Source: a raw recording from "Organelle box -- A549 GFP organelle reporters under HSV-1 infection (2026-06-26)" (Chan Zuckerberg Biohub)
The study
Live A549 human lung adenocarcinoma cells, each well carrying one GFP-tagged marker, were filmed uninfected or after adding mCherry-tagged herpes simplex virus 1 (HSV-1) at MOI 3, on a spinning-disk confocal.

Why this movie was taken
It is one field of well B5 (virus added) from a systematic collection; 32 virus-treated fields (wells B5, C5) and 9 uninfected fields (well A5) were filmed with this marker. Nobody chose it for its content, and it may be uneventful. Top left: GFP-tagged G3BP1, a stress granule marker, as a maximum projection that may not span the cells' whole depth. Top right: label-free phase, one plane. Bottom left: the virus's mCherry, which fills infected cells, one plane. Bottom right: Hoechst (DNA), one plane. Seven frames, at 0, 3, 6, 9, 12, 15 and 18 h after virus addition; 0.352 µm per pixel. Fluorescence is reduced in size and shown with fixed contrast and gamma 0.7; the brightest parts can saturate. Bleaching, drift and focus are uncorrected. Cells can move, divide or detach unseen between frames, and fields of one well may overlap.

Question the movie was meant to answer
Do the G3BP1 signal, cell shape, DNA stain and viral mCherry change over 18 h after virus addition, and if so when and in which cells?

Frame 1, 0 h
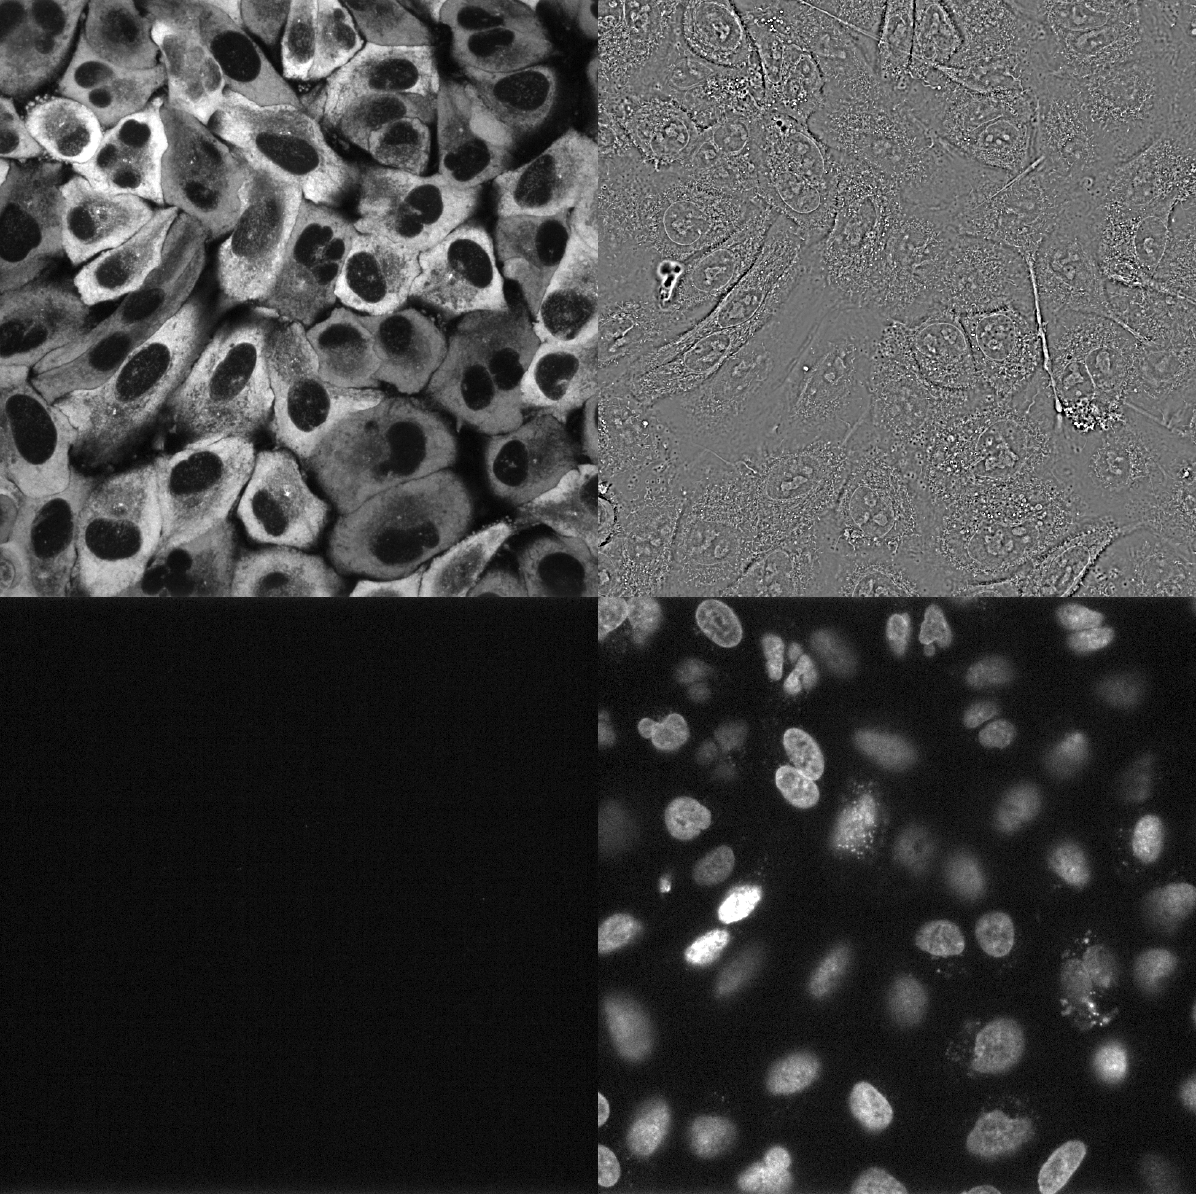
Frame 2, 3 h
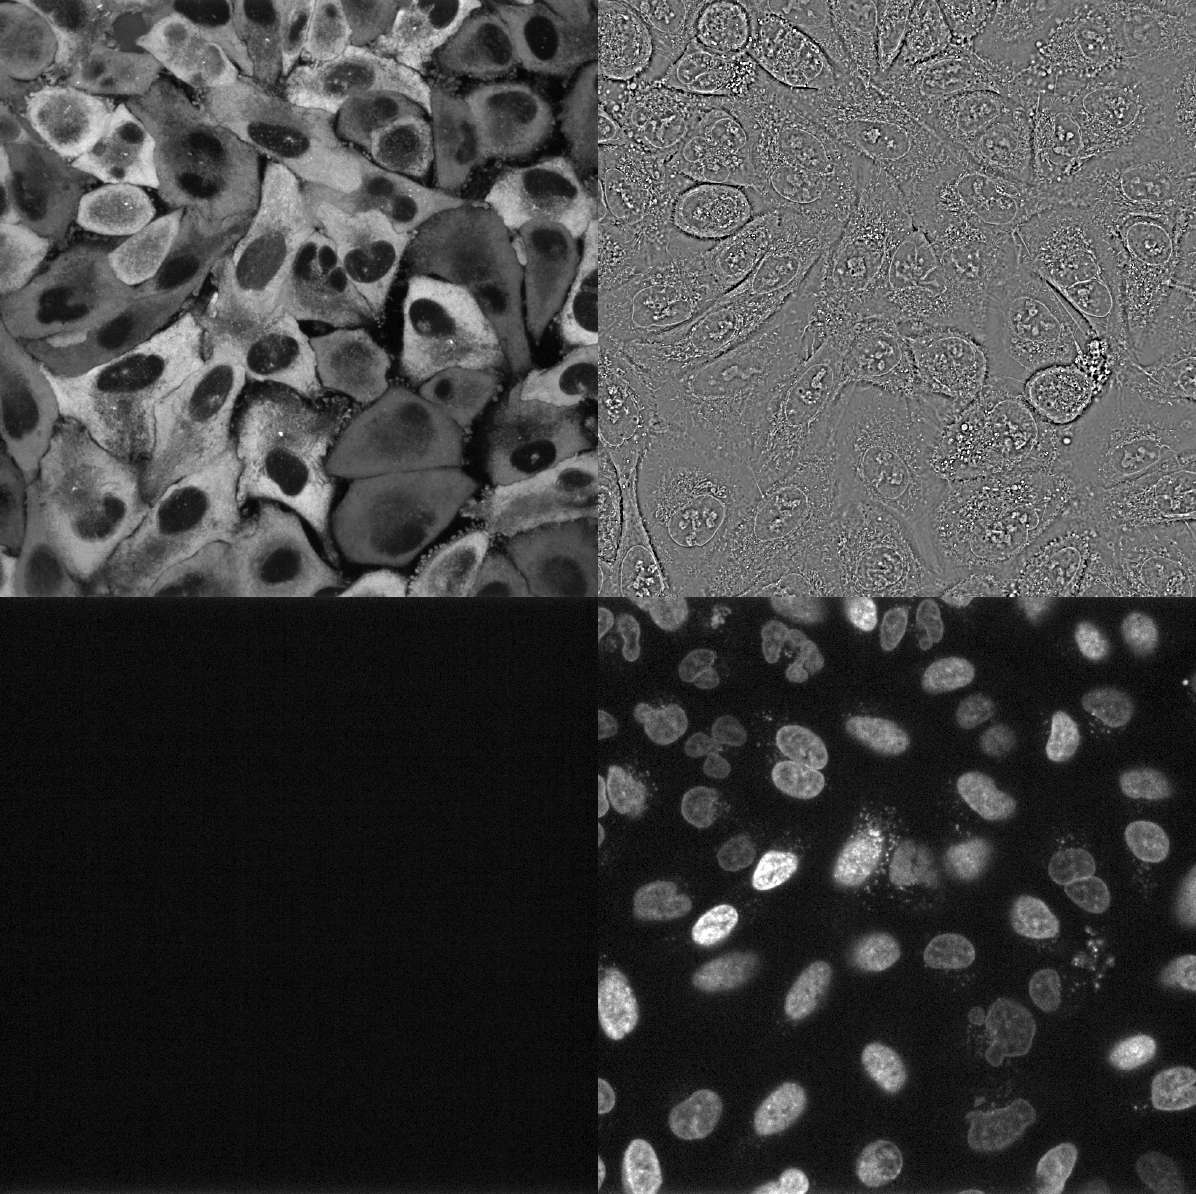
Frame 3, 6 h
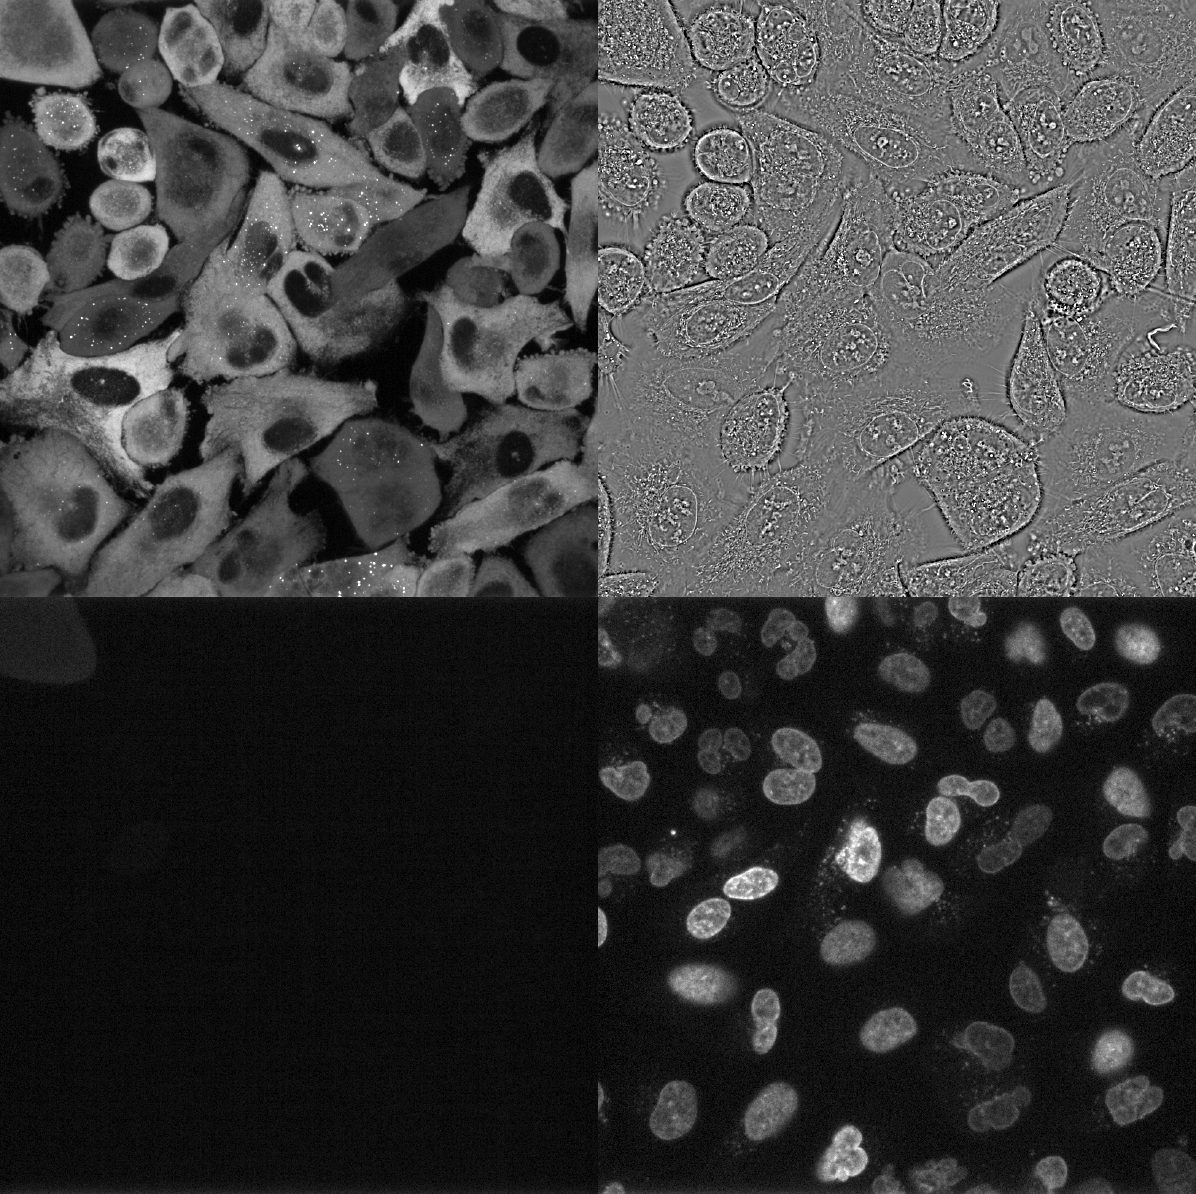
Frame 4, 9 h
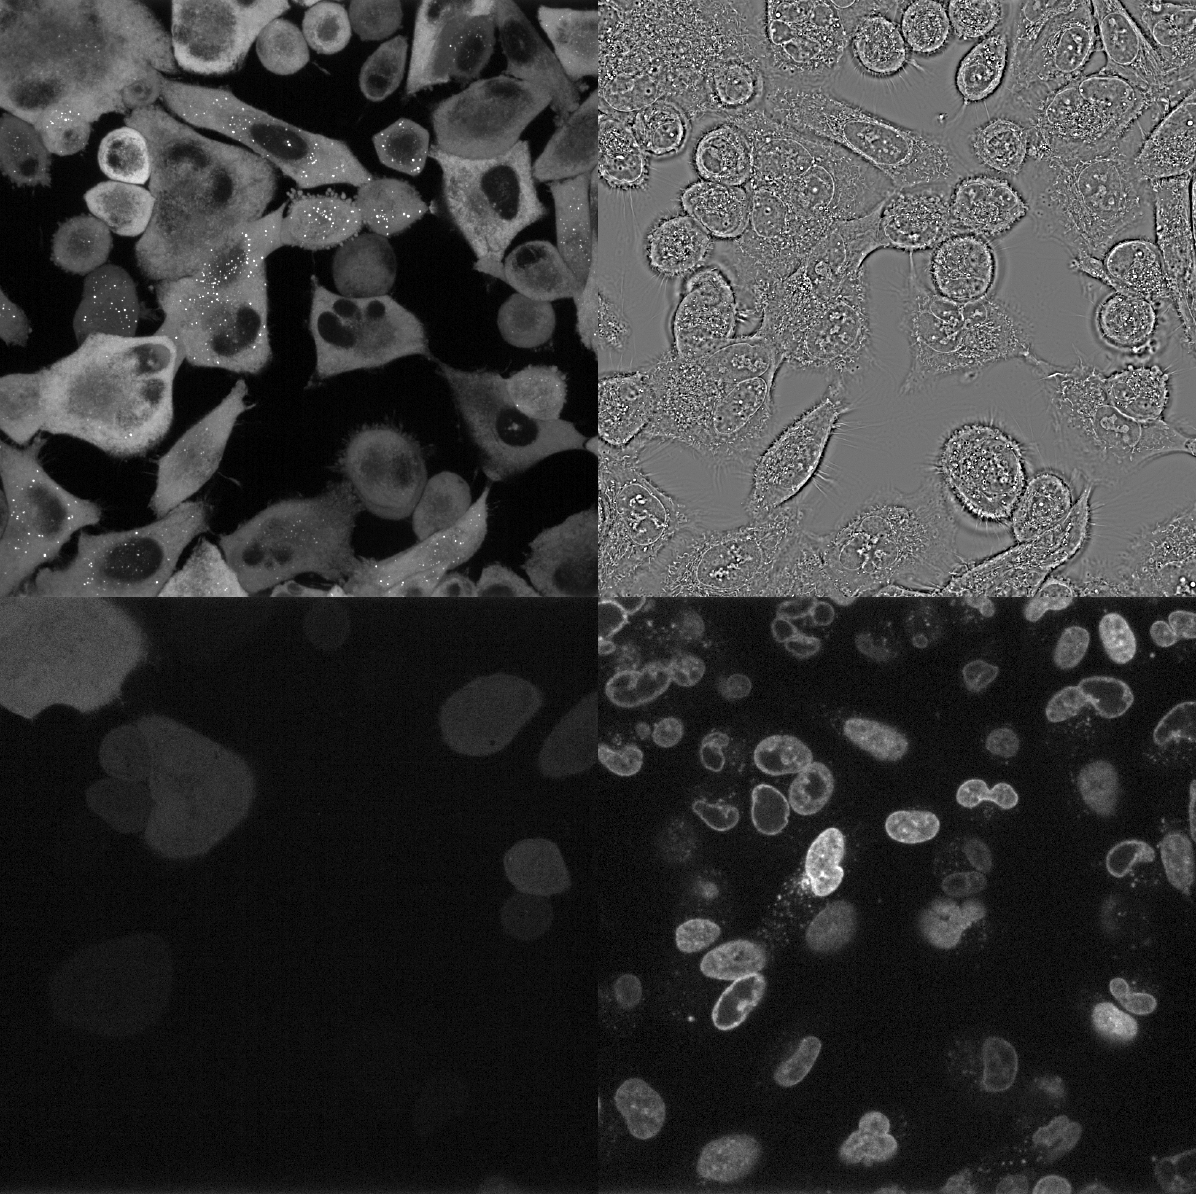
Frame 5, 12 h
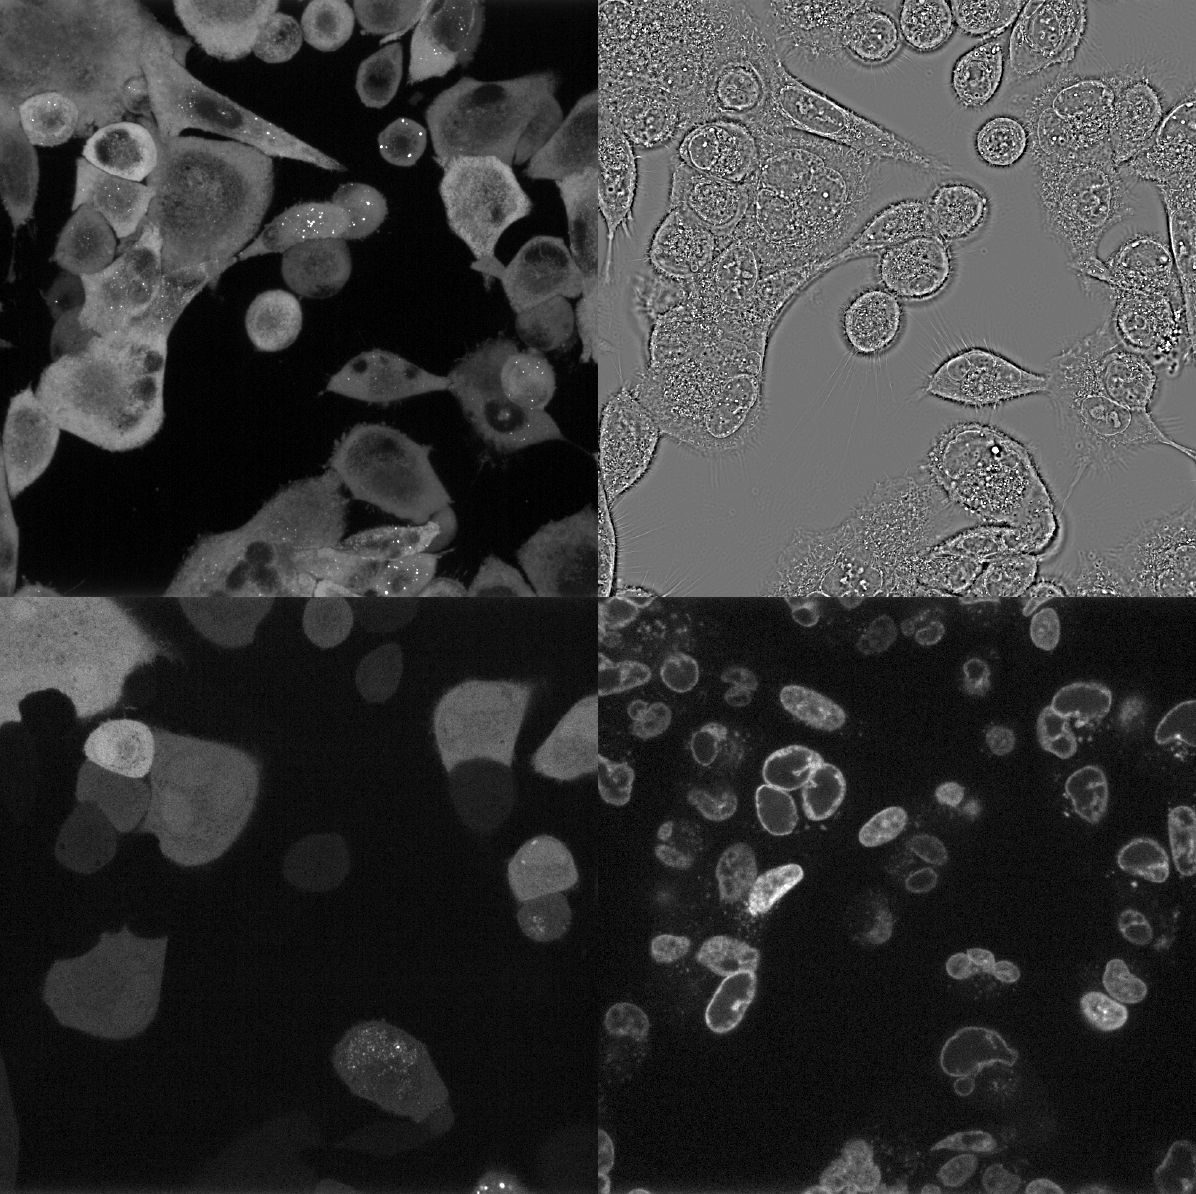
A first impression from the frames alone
Infected cells probably fuse between 6 and 9 h, when mCherry is only just detectable. Seen: compact neighbours vanish while a single mCherry-filled cytoplasm gains a nucleus, and nuclei at different stages of hollowing then share one cytoplasm. Known: HSV-1 glycoproteins can drive fusion. Inference: fusion this early would let a cell with a head start deliver viral products to less advanced nuclei. The merger itself was not filmed, so overlap or detachment of a neighbour remains possible.

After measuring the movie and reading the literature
Herpes-infected lung cells appear to fuse by nine hours
In three places in this movie, lung cells that were separate 6 hours after herpes simplex virus was added appeared by 9 hours as single bodies sharing several nuclei, most likely because the cells fused, although the moment of fusion was not filmed.

The decisive tests could not be run: no frame catches a merger, no membrane is labelled, no stack was available, and nothing blocked fusion. What can be said is that 3 of 3 named sites look like cell fusion between 6 and 9 h.

The clearest is at the upper right. At 6 h a dim cell with G3BP1 puncta lies beside a smoother, brighter cell whose nucleus is already emptying. At 9 h one outline contains both nuclei, recognisable by shape and still at different stages. Viral mCherry is even across it, while a touching cell keeps its border. Left of centre, a two-nucleus cell gains a third, more hollow nucleus as a compact neighbour disappears; only that neighbour had visible mCherry at 6 h. A further cell nearby also vanishes, unexplained. The lower-left pair merges with mCherry still low at 9 h; at the other two sites it is moderate by then.

Three more mergers appear in two fields of a second well; a third infected field was too crowded to judge. Thus 6 events were seen in 3 of 4 infected movies opened, and none in 2 uninfected ones. This was by eye, unblinded, and the uninfected fields hold fewer nuclei, so fewer contacts.

Could image handling produce it? A maximum projection can hide a border between overlapping cells in GFP. It cannot explain the single-plane phase, Hoechst and mCherry panels, where an overlapping neighbour would normally leave a step. Three-hour sampling could hide departure or division. GFP mixing is weak evidence: values lie near the weighted mean of the parents, but after correction for a neighbour's fading the upper-right value also fits the brighter parent alone, and areas do not balance.

The idea that an advanced cell drives its partner's nucleus is not supported. At the lower left the less advanced nucleus did not change between 9 and 12 h beside a hollow one; at the upper right it hollowed no more clearly than one unfused neighbour. Cells infected on their own schedules, then joined, is simpler. Puncta vanished in one merger but not in others.

Syncytia made by HSV-1 are long known. The nearest paper opened, PMC5962101, places drug-induced fusion in Vero cells at MOI 3 in a similar window. What remains is the same individual partners seen before and after in A549 cells, with no drug listed and the strain unstated. It is a probable new case of a known event, and a caution that some 'cells' in these three fields after 6 h may be syncytia.

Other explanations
1. Overlap, or a neighbour leaving (about 8%). For: cells round up and leave here; one cell near A vanishes; C's GFP after drift correction fits the smooth parent alone. Against: C keeps both original nuclei in one outline with even mCherry; A and B gain a nucleus; A's nuclei stay grouped and C's stay in one mCherry body at 12 h.
2. Already multinucleate or lobed nuclei (about 2%). For: uninfected A549 cells are often binucleate or lobed, and one cell of merger F was trinucleate at 0 h. Against: the partners are separate at 6 h at all 3 sites.
3. Division failing between frames (about 2%). For: 3 h gaps. Against: two separate cells precede each merger.
If fusion is real: fusion-from-without by incoming virions is less likely than newly made glycoproteins, because partners are still separate at 6 h, but was not tested.
For uneven nuclei: independently timed infections that later share cytoplasm is the simpler reading than transfer after fusion, and is favoured.

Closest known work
Nearest, opened (passages): PMC5962101. Wild-type HSV-1 in Vero cells at MOI 3 with salubrinal: no fusion at 12 h if the drug was removed before 4 h, 50% if at 6 h, maximal after 8 h, placing its requirement at the onset of late gene expression. Same: HSV-1, MOI 3, similar window. Differs: Vero, drug-induced, endpoint assay. Left as new here: the same partners seen before and after in A549, with no drug listed in the record.
Also opened in passages: PMC10675736, HB94 forms obvious syncytia in Vero at 24 h, HN19 few; PMC3177890, glycoprotein-transfected CHO cells fuse and mix two markers; PMC13556964, review of syncytial HSV-1; PMC4038623, VZV syncytia at 24-48 h.
Abstract only, not opened: PMC5671993, onset of HSV-1 gene expression varies by more than 3 h between cells; PMC3131258 and PMC12499918, fusogenic or rapidly evolving syncytial HSV-1.

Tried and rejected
- GFP mixing as strong proof: downgraded after neighbour drift and unbalanced areas were considered.
- Multinucleation as a count of fusion: rejected, present without infection and at 0 h.
- Faster hollowing after fusion: not supported; B goes against it and the comparison for C is n=1.
- Puncta loss as a general result of fusion: C only; E goes against it.
- Merger E: nearly doubles in area, so a third partner or wrong outlines.
- field_B_5_10: crowded, a bright contracted sheet appears, no merger assigned.
- Automatic mCherry-positive nuclei in uninfected fields (3-4 per frame): the panels show no mCherry cells, only bright top and bottom edges, the likely cause.
- A's nuclei at 15 h were segmented as one object; not used.

